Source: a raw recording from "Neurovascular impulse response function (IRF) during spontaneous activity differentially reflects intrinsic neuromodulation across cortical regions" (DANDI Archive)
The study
The authors use widefield imaging of dorsal cortex in awake, head-fixed mice to ask whether the coupling between spontaneous neuronal activity and blood changes depends on neuromodulators.

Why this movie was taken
It is one of many resting-state recordings, not chosen for its content, so it may be uneventful. Male Thy1-jRGECO1a mouse with implanted cannula, no stimulus, window over one hemisphere, anterior up (possibly rotated or mirrored). Left: population neuronal calcium (jRGECO1a). Middle: norepinephrine (GRAB-NE). Right: total haemoglobin, i.e. blood volume; dilating vessels brighten. All show the same field as change from each pixel's clip median (brighter is more); single cells are not resolved. Ranges, black to white: calcium -5.0 to +15.5% dF/F, GRAB -4.3 to +4.1% dF/F, haemoglobin -3.4 to +10.7 uM. A 54 s excerpt of a 10 min run, 181 frames 0.3 s apart; middle and right panels have every other frame interpolated. Smoothed and masked; fluorescence corrected for haemoglobin absorption, but vessel artefacts can remain; motion and bleaching uncorrected. No scale bar. Body movement was highest at about 6-14, 36-40 and 50-54 s; pupil was 58-68% of eye diameter (recording median 62).

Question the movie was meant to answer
How do calcium, norepinephrine and blood volume vary across the cortex and relate to one another and to arousal during spontaneous activity?

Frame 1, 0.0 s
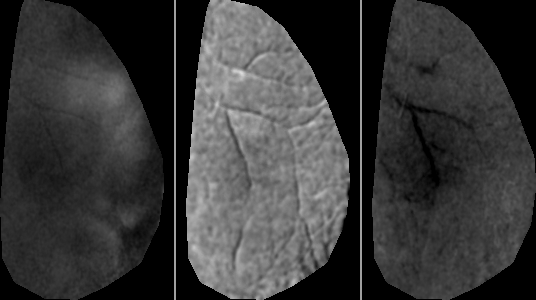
The dorsal cortex of an awake mouse is running here without a stimulus. Excitatory neurons, mostly pyramidal cells under Thy1, report their summed calcium through jRGECO1a. Locus coeruleus axons spread across the cortex and release norepinephrine, sensed by GRAB-NE. Pial and penetrating arterioles set local blood volume. In other work, active neurons and their neighbours dilate arterioles within about a second or two. Norepinephrine, which rises with arousal and movement, can constrict arterioles and capillary pericytes and so redistribute blood toward active regions [PMC12516802], but reports on its net effect disagree [PMC10371106]. The recording asks how these influences combine as the animal's state drifts.

At this moment, before the first strong movement, neuronal activity is regional: a lateral band in the anterior half is moderately raised, probably sensorimotor cortex if anterior is up, with weaker patches posterolaterally, while medial cortex sits slightly below its median. Norepinephrine is nearly uniform and close to its median, as expected of a diffuse projection; the sharp lines along vessels are probably residual motion or absorption, not release. Blood volume is near its median over most tissue, but a straight, branching medial vessel and the tissue around its end hold less haemoglobin than usual. Its straight course suggests a vein draining tissue that is receiving little blood. The active lateral band has no matching blood increase yet, so any vascular response may still be to come.

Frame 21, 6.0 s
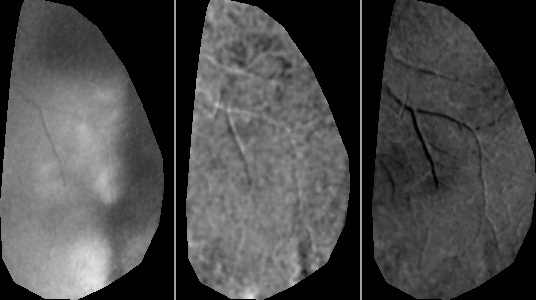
Excitatory neurons across much of the hemisphere have just become active together, as the first strong movement begins. Earlier, a smaller burst spread over anterolateral, medial-central and posterior cortex at 1.5-1.8 s; anterolateral cortex peaked first, at about 6% at 1.8 s, and the posterior patch, probably visual cortex, lasted to about 2.7 s. Lateral cortex then dipped well below its median near 3.6-3.9 s. At 5.4 s, within a single 0.3 s step, calcium rises through posterior, posterolateral and medial-central cortex, strongest in the posterior patch at about 12% by 6.0 s and in central spots that may be limb somatosensory areas. Frontal and lateral cortex stay low, so this is regional recruitment rather than a uniform motion artefact. Sensory feedback, motor-related input and arousal could all drive it.

Arterioles answered the smaller burst. A branch near the medial vein's tip and posteromedial vessels gained haemoglobin at 2.4-3.0 s, about 0.6-1.2 s after the firing, then lost it. Central tissue fell to about 2 µM below its median at 3.6 s, with the medial vein poorly filled, and has only now recovered. The new burst is too recent for its own vascular response.

Norepinephrine shows no widespread rise with burst onset, only fluctuations of about 1%, so any release is not yet detectable.

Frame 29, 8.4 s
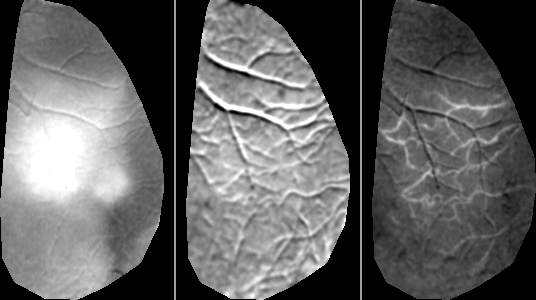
Excitatory neurons in medial-central cortex, probably limb somatosensory and adjoining motor areas, are now firing in repeated strong bursts as the animal moves. Calcium swells at 7.5 s, falls back by 8.1 s and surges again at 8.4 s, while a separate lateral spot stays raised and the posterior patch fades. Such pulsing fits rhythmic limb movement and its sensory feedback better than a steady arousal signal, though limb motion is not shown.

Arterioles have begun to dilate. Fine, winding, interconnected vessels across central cortex gain haemoglobin by 6.6 s, ease at 7.2 s and stand out by 7.8 s, before the surrounding tissue fills much. This probably answers the activity that began at 5.4 s. The straight medial vessel does not join in, as expected of a vein early in a response.

GRAB-NE rises by about 2% between 7.2 and 7.8 s, over frontal as well as central cortex, the first clear widespread increase. Tissue blood volume rises slightly at the same time, so simple absorption cannot explain it, and release with arousal is plausible. The paired edges along vessels at 8.4 s are motion, which makes its size uncertain.

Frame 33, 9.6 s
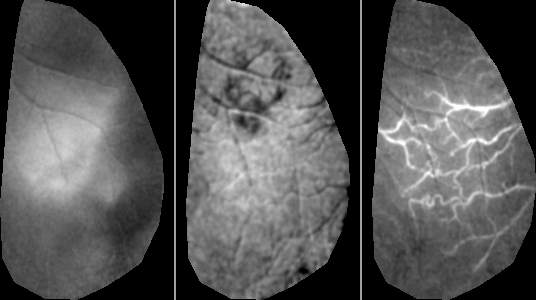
Pial arterioles are now dilating along most of their network, while the neuronal bursts that probably triggered this weaken. Haemoglobin climbs steadily from 8.4 to 9.6 s in the winding, looping vessels and in the trunks reaching the lateral edge, where calcium is low. Dilation outside the active territory suggests a signal conducted upstream along the vessel wall, as described for pial arteries of awake mice [PMC7481125], though arousal-related dilation could contribute. Tissue between the arterioles fills more gently, and the straight veins still gain little, as expected early in a response.

Medial-central neurons stay strongly active at 8.7 s, drop at 9.0 s, partly recover at 9.3 s and fall again, so vessels integrate pulses they do not follow individually.

Norepinephrine is at most mildly raised across central cortex. The sharply bounded, partly ring-shaped GRAB-NE losses that deepen anteriorly from 8.7 s are too focal for diffuse release. They deepen as frontal blood volume climbs from below to above its median, so residual absorption by blood is the likelier cause.

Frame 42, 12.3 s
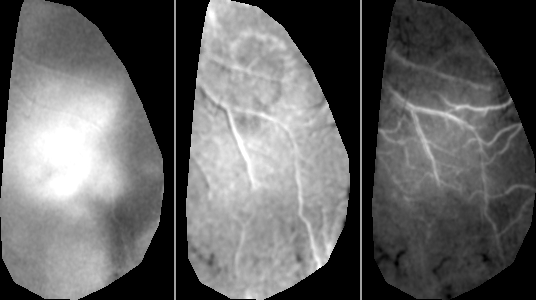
The vascular response to the first bursts peaks and subsides, while neurons begin another strong burst. At 10.2 s dilated arterioles and the tissue between them are full of blood; arterioles then fade, and by 11.4 s the straight medial vessel and its branches stand out. This artery-to-vein order supports their being draining veins, filled by blood passing downstream. The last step of the rise, from 9.6 to 10.2 s, adds about 3-4 µM over frontal, lateral and central cortex alike. That is too fast and uniform for local dilation alone, so a movement-linked pressure or optical change probably contributes.

Excitatory activity dips at 10.2 s, in the same sample, so absorption may deepen the dip. It rebuilds from 10.5 s and by 12.3 s in medial-central, probably limb, cortex again reaches the level of the 7.5-8.7 s bursts. Blood volume is meanwhile falling fast; the earlier dip in firing could contribute, with active constriction possible, and the new burst may drive another dilation.

GRAB-NE falls as blood jumps at 10.2 s and rises broadly by 12.3 s as blood volume drops. Arousal-related release that could favour constriction fits the rise, but bright veins and the anterior losses, which deepen and fade with blood volume, show that residual absorption shapes it.

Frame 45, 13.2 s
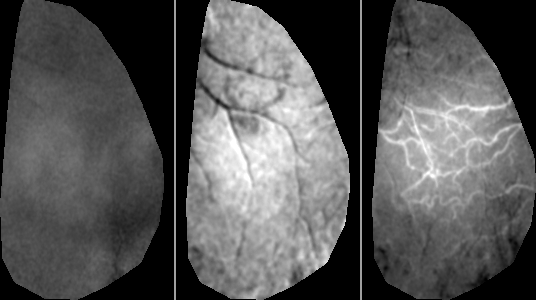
Excitatory neurons have ended their burst, while arterioles in the territory it occupied dilate again. Calcium drops sharply from 12.3 to 12.6 s and is nearly back to its median everywhere by 13.2 s, so firing probably stopped abruptly, with some of the tail being indicator decay.

Haemoglobin falls by about 3-4 µM at 12.6 s over most of the hemisphere and returns by almost the same amount 0.6 s later. Arterioles could hardly constrict and redilate so fast and so evenly, so a movement-linked pressure change or an optical artefact probably explains most of this dip. What remains across it is local: compared with 12.0 s, the winding medial arterioles have refilled by 13.2 s while tissue haemoglobin is almost unchanged. Their delay and place suggest neurovascular coupling to the activity rebuilt since 10.5 s. The medial vein is still full, but the lateral one empties, probably as blood from the first response drains.

GRAB-NE peaks broadly at 12.6 s, in the same sample as the dip, and then falls most in frontal and posterior cortex while staying raised centrally. Norepinephrine release may contribute, but the peak mirrors the blood dip, its vein signals flip from bright to dark, and its anterior losses lift and return, so residual absorption and motion probably account for much of it.

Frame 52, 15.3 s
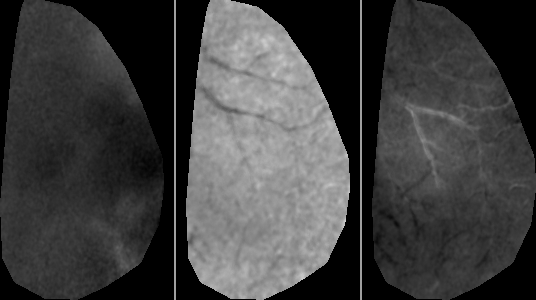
Arterioles end their second dilation as the animal's movement subsides, and blood passes on into the veins. The winding network is still full at 13.5 s. The straight medial vein and its lateral branch are most prominent at 13.8 s, and by 14.4 s most arterioles have faded while the vein stays visible. This repeats the artery-to-vein order of the first response.

Posterior arterioles then overshoot: the branch near the vein's tip, bright at 13.2 s, falls below its median by 15.0 s along with surrounding tissue, easing slightly at 15.3 s. Excitatory activity is now near or below its median, with only weak, shifting posterolateral patches, so lost dilating drive probably contributes; active constriction is also plausible.

GRAB-NE is evenly and mildly raised at 15.3 s, compatible with lingering norepinephrine that could favour constriction. However, it dips and its anterior losses deepen at 13.8 s, then both recover as blood volume falls, strengthening the case for residual haemoglobin absorption.

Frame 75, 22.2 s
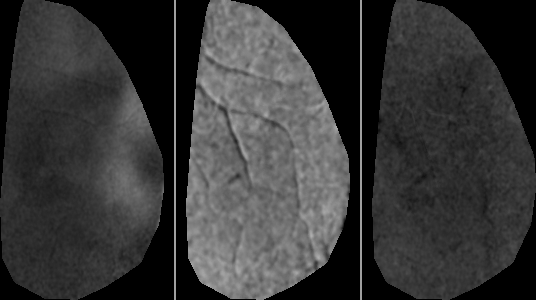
Excitatory activity shifts from the medial-central cortex recruited during movement to brief lateral and frontal events. A frontal patch, probably motor cortex, and lateral cortex, probably whisker or orofacial somatosensory, rise together from 16.5 s. Lateral calcium swells at 18.6 s, is strongest at 19.2 s, falls below its median by 19.8 s, and returns by 21.0-22.2 s, while medial-central cortex stays low. Coupled sensorimotor circuits, with or without small facial movements, could produce this; body movement stays low until 22 s.

The vasculature settles to baseline. Posterior arterioles recover from their undershoot by 16.5 s, and the medial vein empties slowly, losing its contrast by 22.2 s. Lateral cortex gains only about 1 µM at 19.8-20.4 s, roughly 0.6 s after its strongest event, so these weaker, shorter bursts give arterioles little drive, though probably not none.

GRAB-NE falls broadly from 16.5 to about 21 s, then partly recovers. Tissue blood volume changes little meanwhile, so declining norepinephrine after movement is plausible, though bleaching or residual absorption could contribute. The paired vessel edges at 18.6 s reflect brain motion.

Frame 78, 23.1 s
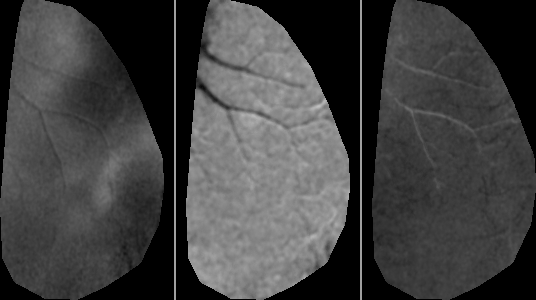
Excitatory neurons pass through a brief, widespread quiet phase and then reactivate together. The lateral and frontal activity present at 22.2 s collapses within 0.3 s. By 22.8 s, lateral and anterolateral cortex lie well below their median, leaving only a weak central spot. At 23.1 s calcium rebounds through frontal and medial cortex and a curved lateral band, probably somatosensory, while pockets anterolaterally and posterolaterally stay low. This fast alternation resembles the synchronized down-up fluctuations known from quiet wakefulness. However, body movement, low for the previous 8 s, averages about three times higher in this two-second window, so a small movement or arousal shift may well drive the rebound; its exact moment is not resolved. In other work such fidgets drive much of the spontaneous cortical and vascular activity [PMC8802326].

GRAB-NE rises slightly and diffusely by 23.1 s, compatible with modest norepinephrine release, but one small change does not establish it.

Tissue blood volume stays near its median and the winding arterioles do not fill, so no vascular response to the rebound is visible yet. The straight veins gain sharp haemoglobin contrast, matched by dark lines in GRAB-NE; with their paired edges, this suggests brain motion or residual absorption rather than venous filling.

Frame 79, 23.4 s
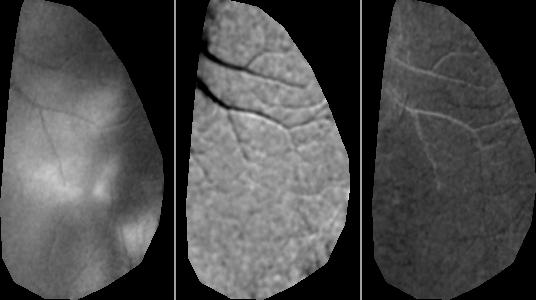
Excitatory neurons extend the rebound into a strong burst that shifts from frontal toward central and posterior cortex. Within 0.3 s, calcium surges through medial-central cortex, with strong foci around the tip of the medial vein and at the posterior end of the earlier lateral band. The previously quiet posterolateral pocket also lights up, probably auditory or lateral visual cortex. Meanwhile frontal activity fades and the outer lateral strip goes quiet. This staggered recruitment could be a cortical wave travelling backward, as known from other work, or separate areas activated in sequence; two samples cannot distinguish them. The central territory resembles that recruited during strong movement, and body movement is modestly raised now, so limb feedback from a small movement is a likely driver, with internally generated activity possible.

GRAB-NE shows no matching tissue rise, so the burst has no detectable norepinephrine counterpart; darker vein lines are probably motion or absorption. Arterioles have not filled, as expected so soon after firing begins.

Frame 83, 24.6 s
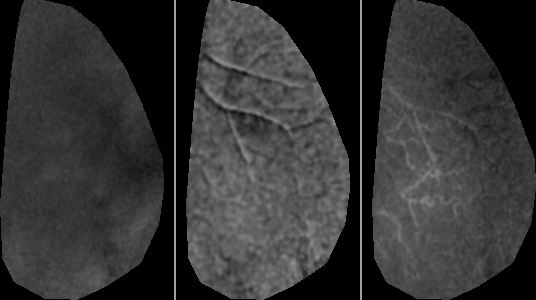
Cortical neurons finish the burst in a front-to-back order, and arterioles over its strongest central territory begin to dilate. As medial-central calcium fades at 23.7 s, a posterior patch, probably visual cortex, lights up and outlasts it through 24.0 s; by 24.6 s nearly the whole hemisphere is near or below its median. This strengthens the case for backward-shifting recruitment, but the posterolateral area fired alongside central cortex, so it was not a simple single wavefront.

Haemoglobin appears first in an arteriole near the medial vein's tip at 24.0 s, then in winding branches around it by 24.6 s, while frontal and lateral vessels stay unfilled. The roughly 0.6-0.9 s delay and spatial match suggest local neurovascular coupling, here outside the strongest movement periods.

GRAB-NE falls diffusely, with focal anterior losses returning. Declining norepinephrine could ease constriction, but simultaneous vein-contrast reversal points to motion or residual absorption contributing.

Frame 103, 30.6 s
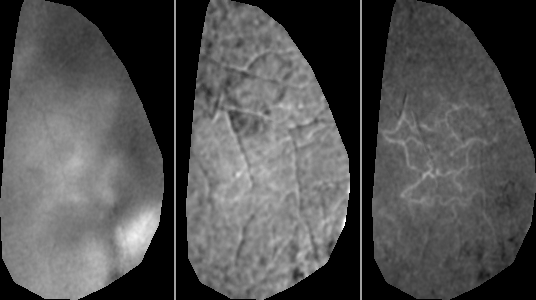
Excitatory neurons pass from several seconds of deepening quiet into another strong burst, again recruiting central cortex before posterolateral cortex. First comes a smaller central event at 24.9-25.2 s, about half the size of the previous burst and again reaching posterior cortex slightly later. Calcium then sinks below its median over most of the hemisphere by 28.5 s. By 29.7 s medial-central and anterolateral cortex surge. By 30.6 s that activity is slightly weaker but broader, while a posterolateral area, probably auditory or lateral visual cortex, fires most intensely. Body movement falls during the quiet and is modestly raised again over 28-30 s, so the alternation may follow small movements, though internally generated down-up dynamics remain possible.

The earlier dilation fades by 26.4 s and blood volume undershoots in central tissue and veins through 28.5 s, probably from lost neuronal drive, with constriction possible. By 30.6 s central arterioles refill, more strongly than after the previous burst, while posterolateral vessels, over the later-firing area, have not.

GRAB-NE shows a mild rise at most. Its anterior losses become a bright patch as blood volume falls and return as arterioles refill, further supporting blood contamination.

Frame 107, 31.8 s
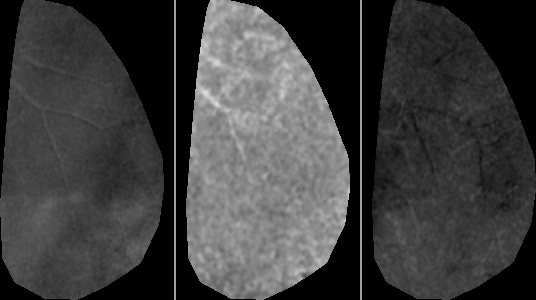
Excitatory neurons finish the burst with posterior cortex firing last, and arterioles narrow again within a second. The posterolateral area fades by 30.9 s as a posterior patch, probably visual cortex, reaches its peak. Calcium then falls across the hemisphere by 31.2 s, leaving weak posterior activity and a brief lateral spot at 31.5 s. This repeats the central-to-posterior order of the previous bursts. The repeat suggests a preferred route, but modest body movement accompanied these bursts too, so it does not show that they arise internally.

Central arterioles fade from 31.2 s, and by 31.8 s blood volume is below its median over much of the cortex. Posteromedial branches fill only faintly and posterolateral vessels not clearly, although about 0.9-1.2 s has passed since those areas fired intensely, so dilation does not simply scale with calcium.

GRAB-NE rises broadly at 31.5-31.8 s, so norepinephrine-driven constriction could be curtailing the response. However, the brightening anterior losses and the veins, bright in GRAB-NE but dark in haemoglobin, indicate that residual absorption contributes.

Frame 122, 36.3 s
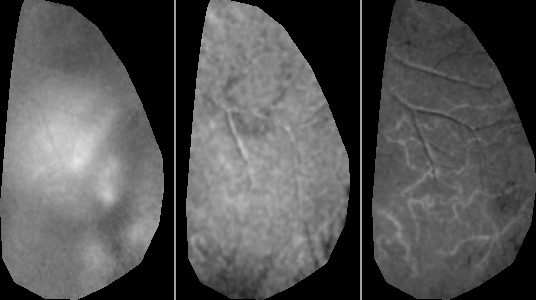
Excitatory neurons leave another deep quiet phase and fire across most of the hemisphere as the second strong movement begins. Calcium sinks through 33.3 s, lowest laterally, with only small foci active, and the lateral rim recovers by 34.8 s. At 35.1 s posterior, posterolateral and central cortex all start within one 0.3 s step, strongest in posterior, probably visual, and posterolateral cortex; by 36.3 s medial-central, probably limb, cortex surges past them. The order of the peaks therefore reverses that of the last bursts, while any order at onset is unresolved. Arousal or visual input could favour posterior cortex before limb feedback builds.

Blood volume bottoms near 32.4 s and slowly recovers, with posterolateral vessels holding slightly more blood at 33.0-34.2 s, too late to be a clear answer to the 30.6 s firing. By 36.0 s winding arterioles fill across central and posterior cortex, about 0.9 s after onset, too soon to answer the central surge. The vein edges partly reflect motion.

GRAB-NE declines from 32.4 s, then rises by 1-2% in central and frontal cortex between 35.4 and 36.0 s, where blood volume also rises slightly. Posterior GRAB-NE does not follow, and its posterior edge flips from bright to dark as movement starts, probably a motion or blood artefact.

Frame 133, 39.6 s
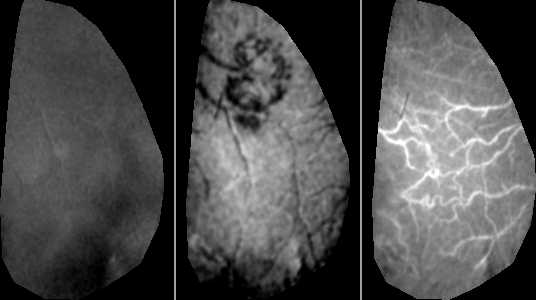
Movement-related firing in medial-central cortex, probably limb sensorimotor, has driven a large arteriolar dilation, second only to the one near 10 s, and blood is now filling the tissue. Excitatory neurons peak at 36.9 s, stay high with a separate lateral focus, and surge again at 38.7 s almost as strongly, joined by posterior, probably visual, cortex at its highest level so far. Firing then collapses within a second; by 39.6 s calcium is near its median, and below it posteriorly.

Winding arterioles strengthen from 37.8 s, with lateral trunks included. Posterior branches instead fade by 37.8 s and refill by 39.6 s, about a second after the posterior burst. The straight veins are only beginning to fill.

GRAB-NE rises broadly from 37.2 s and is high at 37.8-39.0 s, about 3% centrally. Central blood volume rises alongside, so absorption cannot account for it and norepinephrine release with arousal is likely. Frontal tissue stays near its median and posterior tissue loses blood although posterior neurons fire; constriction or weaker posterior coupling could explain that. Between 39.0 and 39.6 s blood volume jumps by more than 2 µM everywhere while GRAB-NE drops by about 3% and the anterior losses return. This shift is too sudden and uniform for local dilation alone, so absorption and probably a movement-linked pressure or optical change contribute.

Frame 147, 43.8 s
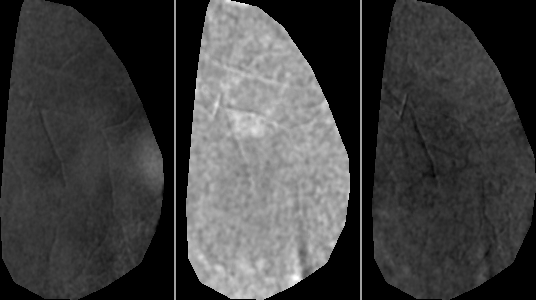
Arterioles end this dilation as movement stops, and blood passes into the veins: by 40.2 s the winding network dims while the medial vein fills, and at 40.8 s the medial and lateral veins still stand out. Blood volume then undershoots over most of the hemisphere, deepest in posteromedial arterioles at 41.4-42.0 s, and recovers by 42.6-43.2 s. Posterior neurons are in deep quiet from 39.6 s, so lost dilating drive probably contributes, with active constriction possible. By 43.8 s tissue and medial vein again hold little blood.

Excitatory activity again moves away from limb cortex after movement. A weak medial-central event at 41.7 s gives way to brief lateral foci, probably whisker or orofacial, through 43.8 s, with at most a slight, transient filling of lateral arterioles at 43.2 s.

GRAB-NE stays broadly raised for seconds after movement, fitting lingering norepinephrine that favours constriction. The anterior losses invert as blood drains, again indicating absorption, but GRAB-NE and tissue haemoglobin rise together from 42.3 to 43.2 s, which simple inverse contamination cannot explain.

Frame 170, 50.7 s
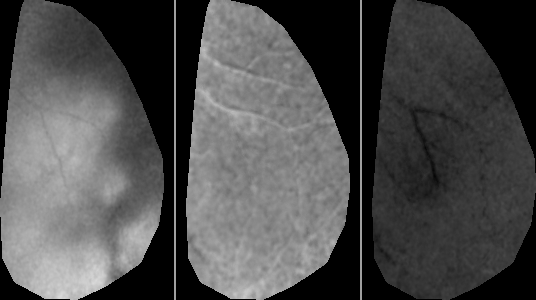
Excitatory neurons leave another quiet phase and fire together across most of the hemisphere as the third strong movement begins. Lateral foci give way at 46.2 s to a moderate event in medial-central and lateral cortex; by 47.4 s only small posterolateral foci persist, and nearly everything is quiet by 49.5 s. From 50.4 s central, posterior and posterolateral cortex rise together within one step and are all strongly active at 50.7 s, while frontal cortex and the lateral rim stay low. Arousal, visual and limb-related inputs probably converge; any recruitment order falls between samples.

Blood volume stays mostly low. The 46.2 s event, reaching about 4%, is answered at 46.8 s by a small, brief gain of nearly 2 µM in medial-central cortex and a faint branch near the medial vein's tip. By 48.0-48.6 s central and posteromedial blood volume is again well below its median, probably from lost drive, with lingering norepinephrine-driven constriction possible. The medial vein and tissue near its tip remain poorly filled at 50.7 s, so the new burst has no visible vascular response yet.

GRAB-NE falls until 46.8 s, peaks briefly near 48.6 s without a burst, and does not rise clearly with the new firing. The brief peak coincides with low blood volume, and the anterior patches suggest residual absorption, so norepinephrine's own course is uncertain here.

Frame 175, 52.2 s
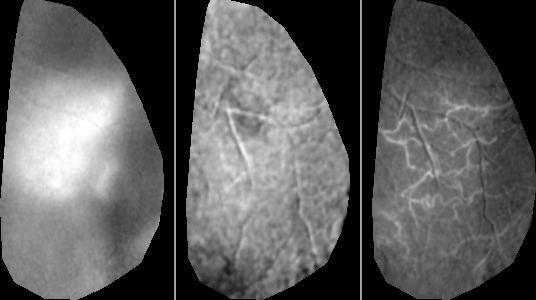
Excitatory neurons keep firing as movement continues, and arterioles over the active territory dilate. Broad recruitment narrows to central, probably limb sensorimotor, cortex: a focus near the medial vein's tip peaks at 51.0 s, anterolateral central cortex at 51.3 s. Posterolateral and then posterior firing fade, and after a lull the whole central area surges at 52.2 s. These pulses again fit limb feedback.

Haemoglobin appears in one branch near the vein's tip at 51.0 s. By 51.6 s it outlines the winding network, including posteromedial branches, and lateral trunks strengthen by 52.2 s. This dilation precedes the 52.2 s surge, so it probably answers activity that began at 50.4 s. Frontal tissue fills little, and the straight veins have not filled.

GRAB-NE rises by about 2% in central cortex by 51.6 s and stays there, with smaller rises frontally and a return to or below the median posteriorly by 52.2 s. Central blood volume rises too, which simple inverse contamination would not explain, so norepinephrine release probably follows burst onset without preventing dilation. Vein reversals and focal anterior and posterior losses still indicate artefact.

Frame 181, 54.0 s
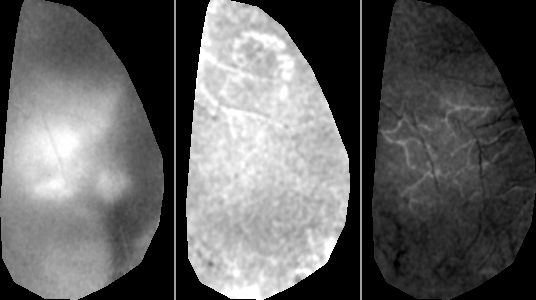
Central neurons keep firing in pulses with movement, but blood volume contracts to the territory they occupy while the GRAB-NE signal climbs. Excitatory activity in probable limb cortex weakens at 52.8 s as a separate lateral focus peaks, then surges again at 53.4-53.7 s. A posterior, probably visual, patch joins at 52.5 s and again at 53.7 s and stays well above its median between.

Posteromedial arterioles empty first, by 52.8 s, and at 54.0 s frontal and posterior tissue is below its median. Central arterioles dim but stay filled, without the larger dilation expected after the 52.2 s surge. Posterior cortex thus loses blood while its neurons still fire, so weak firing alone does not set where blood is lost; posterior coupling has been weaker throughout.

GRAB-NE rises broadly from 53.1 s to its highest level yet at 54.0 s. Norepinephrine-driven constriction that spares the most active cortex could produce this pattern. However, between 53.4 and 54.0 s blood volume falls by 1.0-1.4 µM everywhere as GRAB-NE rises by 1.1-1.5%, and the anterior ring and posterior rim, formerly losses, turn bright, so absorption exaggerates the opposition. Central GRAB-NE rises where blood is best retained, so simple inverse contamination is not the whole explanation. The clip ends before the last surge's vascular response could be followed.

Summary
Excitatory neurons in this awake cortex fire in regional bursts that closely follow body movement, including small movements. Arterioles dilate over central active territory about a second later, and norepinephrine released with arousal may limit that dilation. During strong movement (6-14, 36-40 and 50-54 s), neurons fired in strong pulses in medial-central, probably limb sensorimotor, cortex, with posterior and posterolateral areas joining at times. Winding arterioles filled most at 8-11, 13 and 37.8-39.6 s, moderately at 30.6 and 51.6-52.2 s, and weakly at 2.4, 24.6 and 46.8 s. After several of these dilations, straight veins filled as arterioles faded (11.4, 13.8 and 40-41 s), and blood volume then undershot, most clearly posteriorly (15.0 and 42 s), probably from lost neuronal drive with possible constriction. Between strong movements, activity moved to lateral and frontal cortex (16.5-22 and 42-46 s) with little vascular response, and quiet phases gave way to bursts at 23.1-24 and 29.4-31 s, when body movement was modestly raised. GRAB-NE rose near 7.8, 12.6, 31.8, 37.8-39 and 51.6-54 s. At 10.2, 12.6-13.2 and 39.6 s blood volume jumped or fell by 2-4 µM across the whole hemisphere within 0.6 s, mirrored by GRAB-NE; local arteriolar changes alone cannot explain this.

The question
The movie answers this partly. Calcium varies by region and within fractions of a second, and its mean over two-second windows follows body movement (r about 0.9). Blood volume follows central firing about 1.2 s later (r about 0.8, roughly 0.4 µM per 1% calcium), but couples weakly to posterior and hardly to posterolateral firing. GRAB-NE is broader. It rises with central blood volume at 7.8, 37.8 and 51.6 s, where release is most credible, and opposes blood volume at 12.6, 39.6 and 54.0 s, where absorption is hardest to exclude. It rises with pupil size across the clip (r about 0.7), but in another mouse a mutant sensor designed not to bind norepinephrine also rose with the pupil, so that match alone does not prove release. Whether norepinephrine constricts vessels here stays open: absorption and motion contaminate GRAB-NE, and there are only three strong movement periods.

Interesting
1. Four smaller bursts (1.8, 23.4, 24.9 and 29.7 s) peaked in central or anterolateral cortex 0.3-1.2 s before posterior cortex, whereas posterior cortex was strongest at the onset of strong movement (5.4 and 35.1 s). All but the movement onsets came with only modest movement. Small and large movements, or arousal and sensory input, may recruit cortex by different routes. Confidence is low to moderate; many bursts, faster imaging, and tracking of face and limbs would test it.

2. Posterolateral neurons fired intensely at 30.6 s with barely any filling, while central firing of similar or smaller size drew clear dilation. Another recording from this mouse shows the same contrast, so it probably reflects region, such as vessel supply or coupling strength, more than recent vascular history. Confidence is moderate to high for the mismatch and low for its cause. Regional response models and vessel-resolved imaging would test it.

3. Lateral trunks dilated beyond the firing territory (9.6 and 38.4 s), possibly through conduction along the vessel wall, as retrograde dilation is known in awake mice [PMC7481125]. Confidence is moderate for the spread and low for the mechanism, since arousal could also dilate them. Focal optogenetic stimulation with diameter imaging, before and after disrupting endothelial conduction, would test it.

